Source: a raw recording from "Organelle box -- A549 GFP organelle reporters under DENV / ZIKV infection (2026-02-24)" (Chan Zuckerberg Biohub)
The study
Live A549 human lung adenocarcinoma cells, each well carrying one GFP-tagged organelle marker (six in all), were imaged in 3D every 6 h on a spinning-disk confocal, uninfected (two wells) or infected with dengue or Zika virus.

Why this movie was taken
It is one of 9 dengue fields, all from well C6, with the PEX3 marker; the collection allows comparison with Zika (D6) and uninfected (A6, B6) wells. It was not chosen for what it shows and may be uneventful. Left: GFP-PEX3, marking peroxisomes, as a maximum projection that may not span the cells' whole depth (gamma 0.7, fixed contrast, reduced in size; brightest parts can saturate). Right: label-free phase, one plane, same field. 0.352 µm per pixel. Only 4 frames: 0, 6, 12 and 18 h after the first; filming began a few hours after virus addition, dose not given. No channel reports which cells are infected. Cells may move, divide or detach unseen between frames. Bleaching, drift and focus are uncorrected. Fields of one well may overlap and are not independent replicates.

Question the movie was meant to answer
Do the amount, brightness or distribution of the PEX3 signal, or the cells' number and appearance in phase, change over 18 h in the dengue well, or stay the same?

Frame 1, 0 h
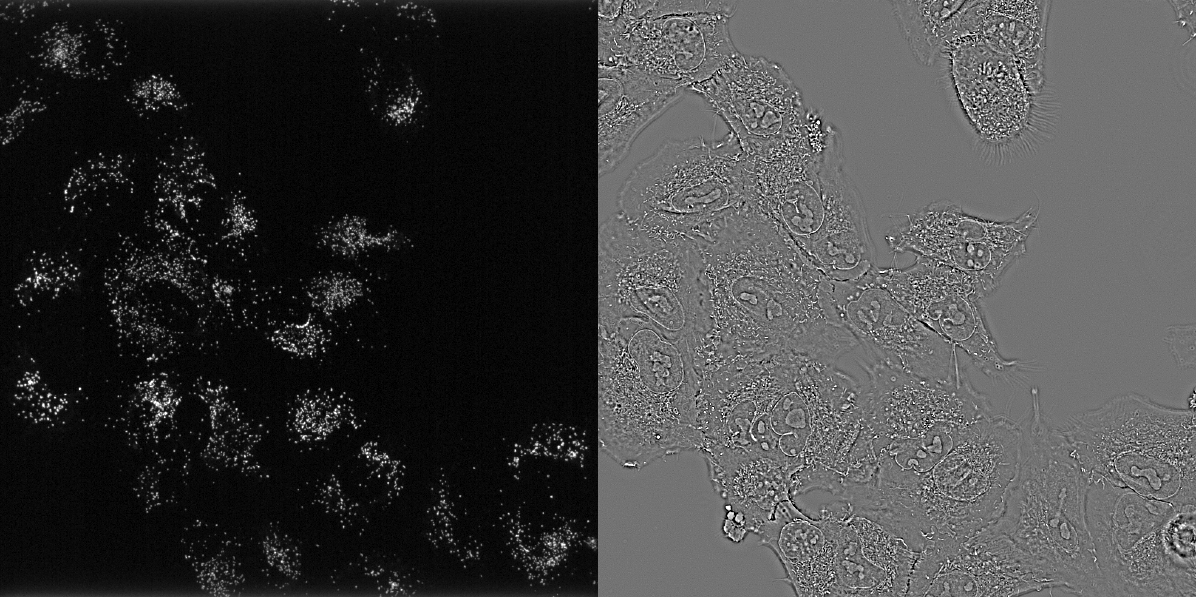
The system is a patch of A549 lung epithelial cells whose peroxisomes are marked by GFP-PEX3. PEX3 sits in the peroxisomal membrane and docks PEX19, the chaperone that delivers newly made membrane proteins, so it helps build the organelle. Peroxisomes oxidise very-long-chain fatty acids, make ether lipids, break down peroxide and host some of the antiviral adaptor MAVS. In other work, dengue-infected cells lost peroxisomes and type III interferon signalling was dampened (PMC6678468). Dengue capsid binds PEX19, but a Zika capsid mutant that cannot bind it still depleted peroxisomes in A549 cells, so the mechanism is disputed (PMC8874546). The movie can test whether the PEX3-marked population shrinks, dims or redistributes, but not which cells are infected.

At this first time point, already a few hours after virus addition, the peroxisomes look ordinary. Most cells hold many separate puncta, densest near the nucleus and sparser outward, with little diffuse cytosolic signal, so most visible PEX3 is on organelles. One cell has a curved thread beside its nucleus, probably an elongated peroxisome or a tight chain. Density and brightness already differ between cells, so variation alone cannot indicate infection.

In phase, the cells are mostly spread and joined in a sheet with open edges, and most nuclei have clear nucleoli. One cell at a free border bears fine retraction fibres, and a single rounded cell, cut by the edge of the field, may be dividing or dying. There is no widespread cell damage.

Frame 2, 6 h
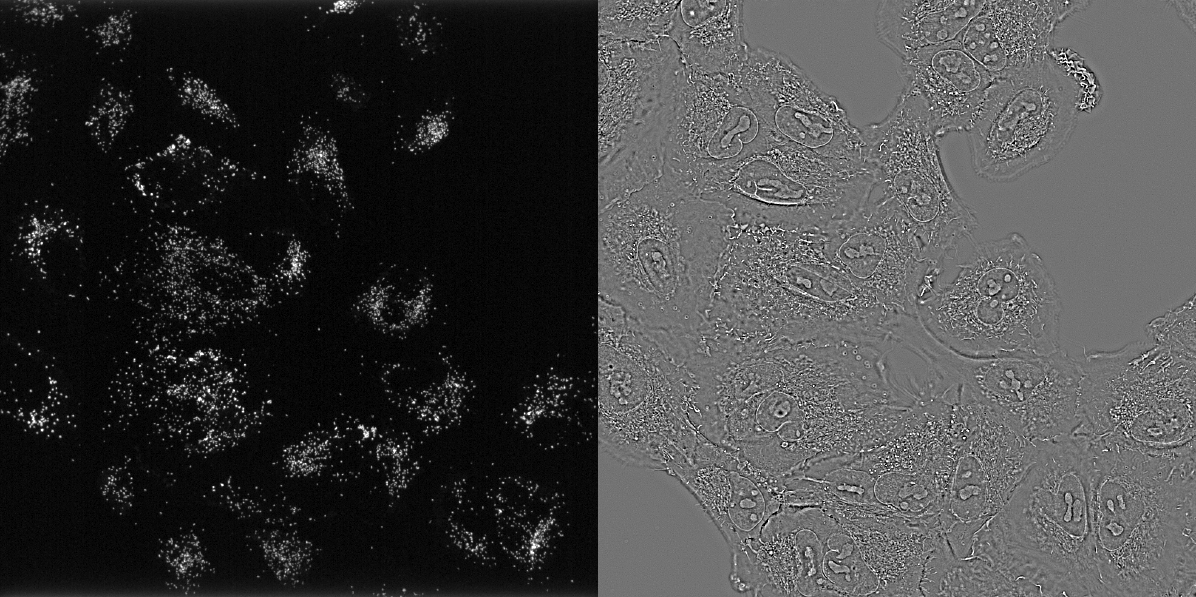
The A549 sheet has rearranged while keeping its peroxisomes. Cells have shifted and spread into part of the open space, which falls from about a third of the field to about a fifth, and the upper island now joins the main sheet, as expected of motile epithelial cells with free edges. Nuclei number just under thirty at both times, so spreading and migration explain this better than growth in number. Six hours between frames makes many individual identities uncertain, although one large cell with a paired nucleolus can probably be followed.

PEX3 still marks abundant separate puncta with little cytosolic haze, so peroxisome membranes persist and there is no obvious field-wide loss. Their placement varies: one free-edge cell holds them in an arc around its nucleus, while another has sparse puncta and bright clumps near its margin. The clumps could reflect altered microtubule transport, tethering or simply cell shape, and cannot be assigned to dengue. The curved thread is no longer evident; it may have divided or dispersed.

Phase shows intact nuclei and no widespread cell damage. The rounded cell at the field edge is no longer seen and may simply have left the view. A compact granular body beside the upper island is possibly a dying cell or its remains.

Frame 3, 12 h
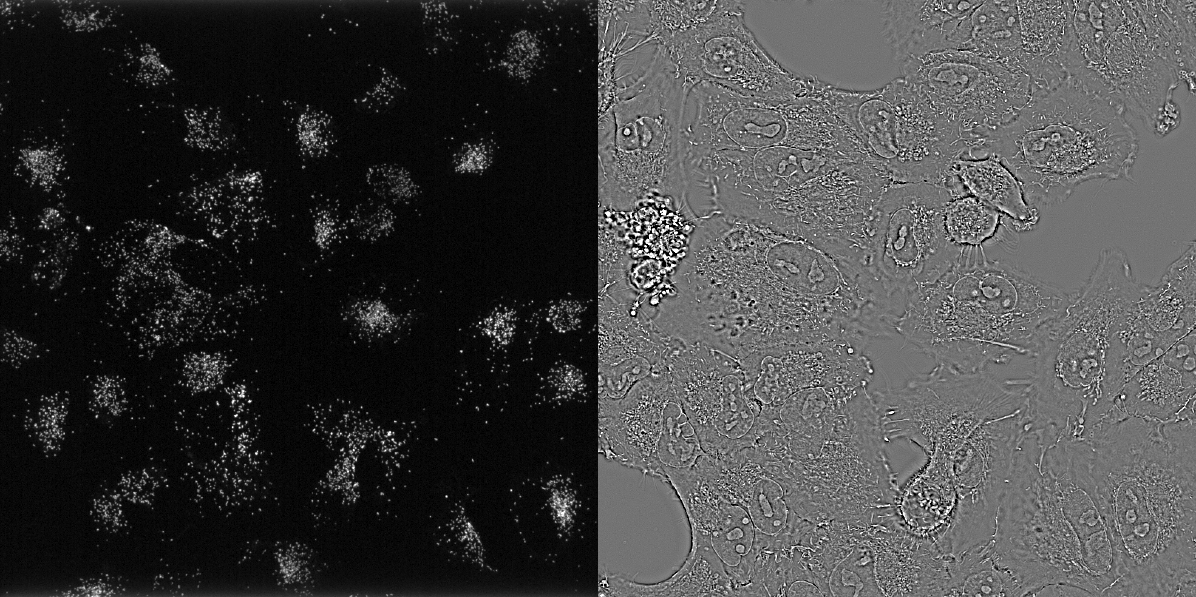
The sheet is still gaining ground while individual cells turn over, and its peroxisomes persist. Open space falls to about a tenth of the field and nuclei rise from roughly 27 to 34, through spreading, migration into view and probably division. Two small, adjoining cells with sharp borders and fine fibres are plausibly recent daughters. Each holds many puncta, as expected if peroxisomes are shared out at mitosis. The puncta are a fifth to a third dimmer than is typical of the field; similar small, paired cells in an uninfected well also have dim puncta, so cell rounding, height above the sheet or recent division is a likelier reason than dengue.

At the free edge, what is probably the same cell has changed its perinuclear arc of peroxisomes into a compact cluster beside the nucleus. Dynein-driven transport toward the centrosome or a change in cell shape could do this; loss is not needed to explain it. Several other cells also hold compact clusters. The large cell followed from earlier does the opposite, its peroxisomes spreading widely to one side of the nucleus, and dark vacuole-like inclusions now appear in its cytoplasm.

Beside it, one cell has apparently broken into a heap of blebs, suggesting apoptosis, and elsewhere another is rounded on a narrow stalk. Neither can be tied to dengue, and PEX3 shows no obvious sheet-wide decline.

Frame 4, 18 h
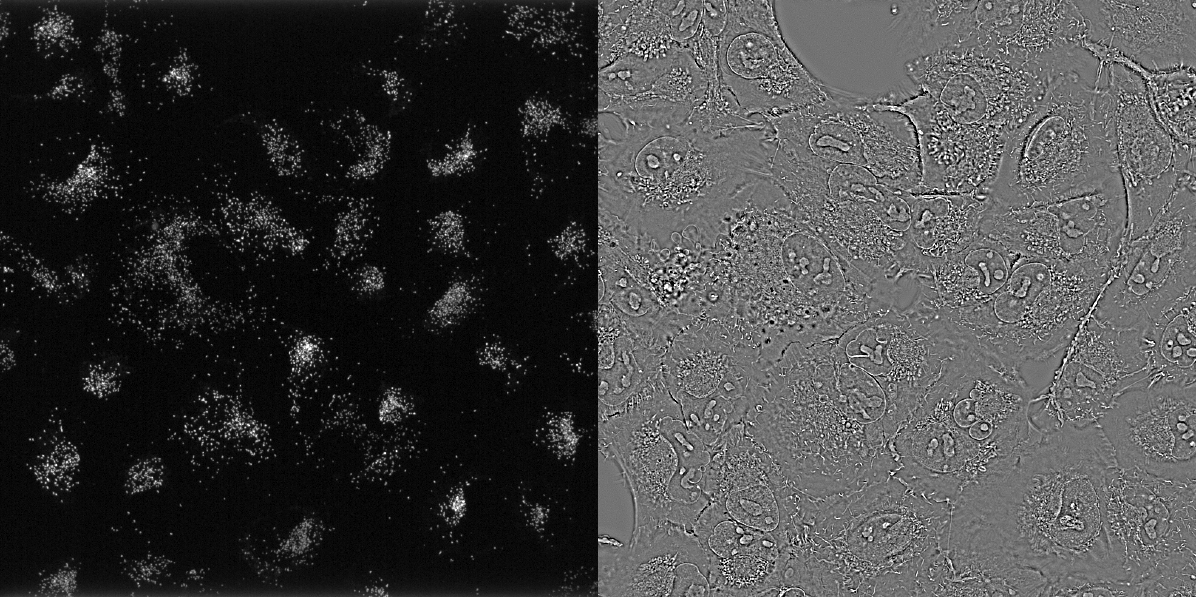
The epithelial sheet has nearly closed and its peroxisomes are still abundant. Cells now fill almost all of the former gaps, with only about 3% of the field open, and nuclei number nearly forty. Taut, sharply contrasted borders on one side probably mark crowded or overlapping edges.

Where one cell held a central peroxisome cluster, two nuclei now lie side by side, each with PEX3 puncta on its outer flank. They are plausibly daughters that inherited peroxisomes, though mitosis went unseen, neighbours may have moved in, and no clear border shows between them, so one binucleate cell is also possible. Other cells hold crescents beside the nucleus. The large vacuolated cell keeps its peroxisomes spread widely, now mainly as a broad crescent on one side of the nucleus, so placement varies from cell to cell.

The blebbed heap has shrunk to a small granular patch that adjoins the large cell, whose dark inclusions are now more widespread. Dispersal or engulfment by neighbours could explain the shrinkage. The stalked cell is no longer evident.

Over 18 h, PEX3 shows no field-wide loss or shift into the cytosol. About 60 puncta per nucleus can be resolved at both the start and the end, and cell death stays isolated. A typical punctum is about a tenth dimmer than at 0 h, but puncta dim by a similar amount in uninfected wells. This does not exclude loss in a few infected cells, or impaired function in peroxisomes that keep their membranes.

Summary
A549 cells spread, migrate and probably divide to fill open space, and they carry their peroxisomes with them. GFP-PEX3 sits in the peroxisomal membrane, where it docks PEX19 to receive new membrane proteins, so its puncta report organelles that keep their membranes.

At 0 h the sheet had open edges covering about a third of the field, and most cells held separate puncta near the nucleus. By 6 h the upper island had joined the sheet. Some cells held peroxisomes in arcs, scattered fields or bright marginal clumps, and the one curved thread was no longer evident. By 12 h more cells filled the field. Some had drawn their peroxisomes into a compact cluster, while one large cell had spread them to one side and gained dark vacuole-like inclusions. Two small adjoining cells were plausibly daughters, and another cell had broken into blebs, suggesting apoptosis. By 18 h only about 3% of the field was open and the blebbed remains had shrunk. Peroxisomes persisted as clusters, crescents and one broad crescent in the large vacuolated cell.

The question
The movie answers this partly. The amount of PEX3 rises with the cells: resolved puncta increase by about a third and total signal by about a quarter, while nuclei go from roughly 28 at 0 h and 27 at 6 h to 34 and 39, leaving about 60 to 75 puncta per nucleus throughout. Brightness falls slightly, a typical punctum being about a tenth dimmer at 18 h. Three uninfected fields dim by 3 to 17% and fill in similarly, so bleaching, cell height or crowding explains this as well as infection does. Distribution changes in individual cells, but the median distance from puncta to the nearest nucleus does not shorten (about 11.5 to 13 µm), and clustering of puncta stays level here and in the uninfected fields. Phase shows smaller gaps at each step, more cells from 12 h, and death limited to isolated cells. No change distinguishes this dengue field from the uninfected ones compared. Infected cells are unmarked, most cell identities are lost between frames, and each condition is one or two wells. Loss in a few infected cells remains possible. Published depletion by the related Zika virus was scored at 48 h (PMC6678468), so filming may also have ended too early.

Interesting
1. Peroxisomes rearrange in opposite directions in cells that can probably be followed. Two neighbours with facing nuclei tighten theirs from about 10 to 6 µm across the median puncta radius (6 to 18 h), while the large cell widens from 15 to 20 µm (0 to 18 h). Crowding, cell spreading or motor balance could each do this. I am moderately sure of the rearrangement, less so of identity, and unsure of the cause. Track cells every few minutes in infected and uninfected wells, then inhibit dynein.

2. Dark inclusions appear in the large cell by 12 h, beside the blebbed heap, and are more widespread at 18 h as the heap shrinks. The cell may be clearing an apoptotic neighbour, although dispersal, or vacuoles or lipid droplets unrelated to the heap, are equally possible. My confidence is low. Image every few minutes with an acid-sensitive dye on dying cells, a lipid dye and a caspase reporter.

3. Two probable daughter cells at 12 h hold puncta a fifth to a third dimmer than is typical of the field, and small paired cells in an uninfected well also have dim puncta. Rounding and height above the sheet, dilution at division, or low expression from one mother could explain this; dengue is not needed. My confidence is moderate that dimming goes with division and low on the mechanism. Track divisions at short intervals, measure PEX3 in full 3D stacks, and stain afterwards for a second peroxisomal protein and dengue antigen.

